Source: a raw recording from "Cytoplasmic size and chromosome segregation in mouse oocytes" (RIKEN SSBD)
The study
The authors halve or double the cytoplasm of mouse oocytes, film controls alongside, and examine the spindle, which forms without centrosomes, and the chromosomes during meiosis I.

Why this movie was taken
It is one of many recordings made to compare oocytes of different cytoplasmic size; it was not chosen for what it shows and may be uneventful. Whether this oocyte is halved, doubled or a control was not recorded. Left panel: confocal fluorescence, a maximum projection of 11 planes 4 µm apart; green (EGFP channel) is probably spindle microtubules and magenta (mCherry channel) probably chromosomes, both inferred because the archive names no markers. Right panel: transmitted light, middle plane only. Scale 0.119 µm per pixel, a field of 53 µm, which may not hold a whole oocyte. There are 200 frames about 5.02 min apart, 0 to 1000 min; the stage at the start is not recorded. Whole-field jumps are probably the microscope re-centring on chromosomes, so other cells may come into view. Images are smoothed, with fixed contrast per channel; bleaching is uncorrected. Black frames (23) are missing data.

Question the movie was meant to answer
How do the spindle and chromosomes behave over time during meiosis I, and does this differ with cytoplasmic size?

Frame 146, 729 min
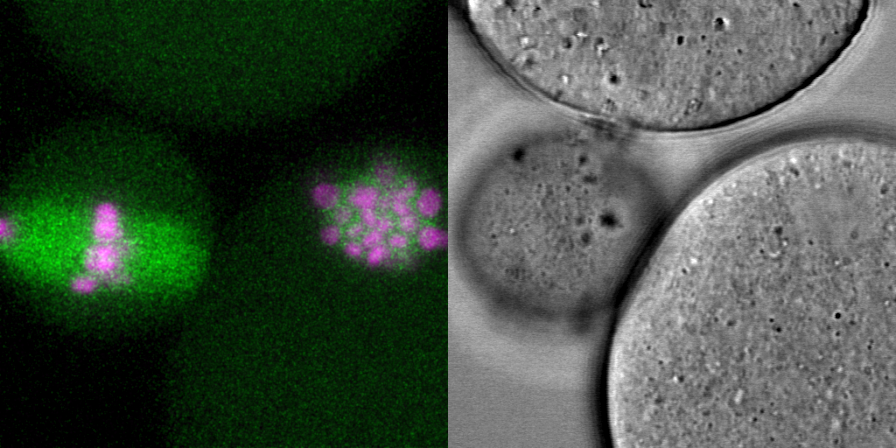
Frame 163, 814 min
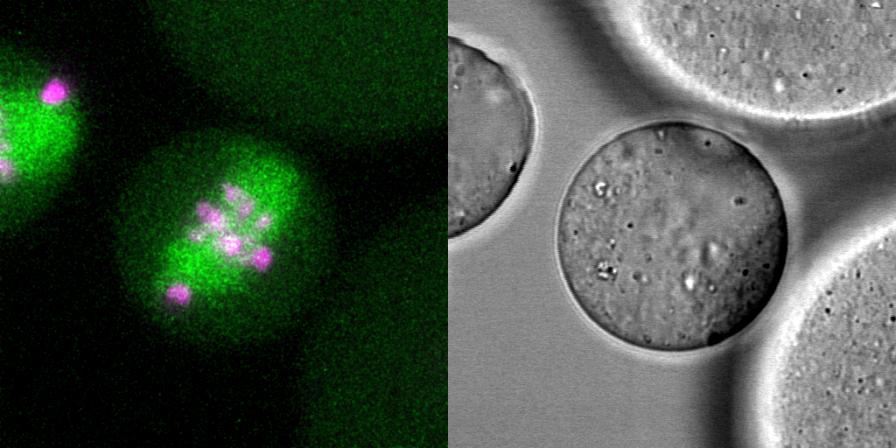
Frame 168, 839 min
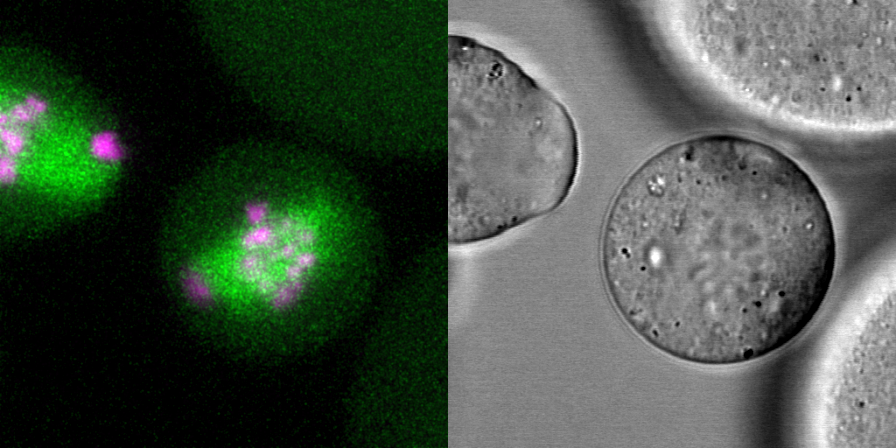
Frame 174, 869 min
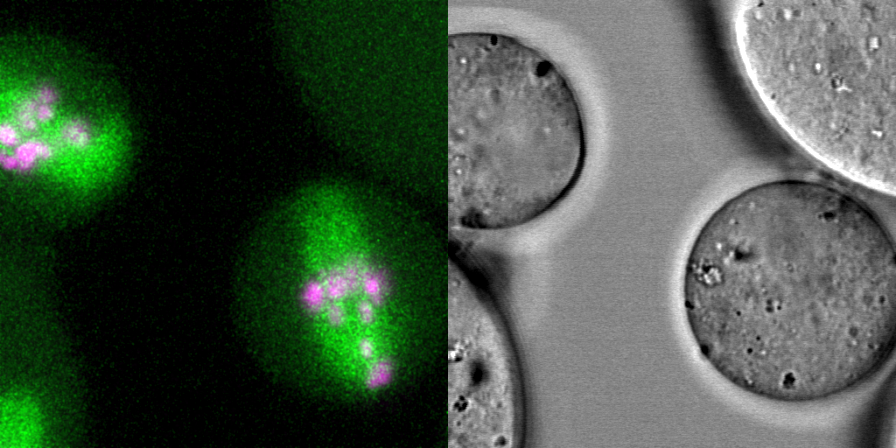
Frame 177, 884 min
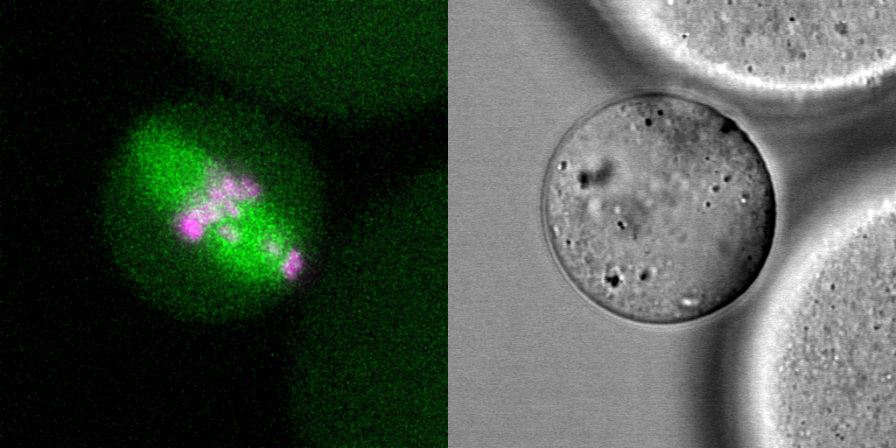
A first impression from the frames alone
Alignment worsens after a good plate, and chromosomes collect at one pole only. Seen: outliers lie at both ends at 648 min but only at one pole by 683-688 min. The plate is tight at 714 and 799 min with little chromatin at that pole. Later the band loosens, bodies lie between band and pole at 869, 910 and 940 min, and two or three bodies form a cluster at the pole by 940-1000 min. Inference: the cell may be losing alignment rather than slowly gaining it, with one pole capturing chromosomes preferentially. A long arrest could weaken sister cohesion (cohesion fatigue), which would free single chromatids; unstable attachment or stronger pull at one pole would look similar. Overlap and rolling make the counts uncertain.

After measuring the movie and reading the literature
Aligned chromosomes drift to one spindle pole
In one tiny cell lying beside a mouse oocyte, probably a cast-off polar body, the chromosomes lined up well but over the next hours several slid one after another to the same end of the spindle; two polar bodies measured in other movies did not show this build-up.

In one of three small cells measured, chromosomes left a good plate and collected at one pole. In the other two, both polar bodies from sister movies, there was no significant net accumulation. Attachment state and sister number cannot be tested in these movies, so the cause is unknown.

The subject is not the filmed oocyte but a cell about 26 µm across beside it. In L35, cells of this kind are born by first polar body extrusion and then build bipolar spindles. Here the birth was off-screen. One fact is against a polar body: its chromatin signal about equals that of the neighbouring meiosis-I oocyte, while in L35 polar body chromatin is about half.

What is seen: outliers lie at both ends at first, and from frame 137 at one. That pole holds about 8% of chromatin in frames 137-162, 20% in 180-189 and 27% in 190-200. Pole signal rises from 142 to 526 units while the rest falls from 1641 to 1385. My first measurement chose the fuller pole in each frame, which could mislead; following the axis instead, the same pole led in 46 of 46 frames from 151 on. Projection is an unlikely source: frames with the spindle lying in the image plane rise from 0.091 to 0.278, area rises as well as brightness, and four thresholds agree. Projection does limit body counts. It also explains much of the reported loosening of the band, which follows apparent spindle length; the band is tight again at frames 195-197.

What is inferred: cohesion fatigue, the reader's proposal, would be expected to send sisters to both poles, and the other pole gains almost nothing. That favours whole chromosomes sliding to one pole, but does not prove it, since a sister could remain at the plate. Brightness does not settle it: late pole bodies are brighter than early outliers, which neither idea predicts. Failure of one ageing, illuminated cell remains a serious rival because the behaviour did not repeat.

The L35 polar body keeps outliers mostly at one pole without significant increase; the much larger L18 polar body gathers its outliers and stays aligned for over five hours. Three cells cannot establish a size effect.

The nearest paper opened, on human cells held in metaphase, already describes late scattering from a good plate; eggs with reduced cohesion scatter too. What is left is a single example in a probable polar body, biased to one pole. The source abstract does not mention it and its full text was unavailable.

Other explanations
(1) Cohesion fatigue (the reader's idea), about 20%. For: hours of arrest, delayed one-by-one loss, as in PMC3149067. Against: only one pole gains. Not excluded if the partner sister stays at the plate.
(2) Gradual failure of this one cell (light damage, ageing polar body), about 30%; it fits non-repetition best and may underlie the preferred reading. Against: spindle length, total chromatin and plate tightness hold to the end.
(3) Projection or rolling artefact, under 5%: in-plane frames, four thresholds and area agree.
(4) Other causes, about 5%, including very slow partial anaphase: no chromatin reaches the other pole and the plate persists.
Separate identity question: a miniature oocyte or nucleus-bearing fragment in meiosis I, about 30%, supported by its chromatin amount.

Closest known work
Nearest opened: PMC3149067 (passages). Human mitotic cells held in metaphase scatter chromosomes after alignment, with single chromatids off the plate and spindle rotation. Same: delayed, uncoordinated loss from a good plate. Differs: mitotic cells, sister separation shown by centromere staining; the passages I read report no one-pole bias.
PMC9858517 (opened as passages): metaphase-II mouse eggs with partly degraded Rec8 scatter chromatids and about 62% of misaligned ones realign in 3 h. Same: meiosis-II setting, live chromosomes. Differs: cohesion experimentally reduced, frequent return.
Not opened: PMC5454377 (premature sister separation in aged meiosis-II mouse oocytes), PMC7253481 (spindle bipolarization in meiosis I and II).
Left as new: one example of progressive loss to a single pole in a probable polar body. I found no live account of this, in abstracts of open papers only.

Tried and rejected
My own first statement that L35 repeats this in part: withdrawn, its rise is not significant and its pole area falls. Pole chosen by chromatin amount: biased, replaced by axis continuity. Steady plate loosening: no trend, tied to apparent spindle length. Spliced or repeated frames: none in 110-200. Bleaching: total chromatin stable. Clipping: saturated chromatin pixels at most about 5%. Body counting as main measure: only 5-14 bodies resolved per frame. Body brightness to tell chromatids from chromosomes: late bodies brighter, not decisive. Chromatin amount to identify the cell: conflicts with polar body identity. Plate displacement as cause: plate nearer the opposite pole at 185-191 (8.0-9.6 against 11.4-12.1 µm), after accumulation began, so possibly a consequence; in 138-142 it was already slightly nearer that pole (10.4-11.2 against 11.8-12.7 µm).

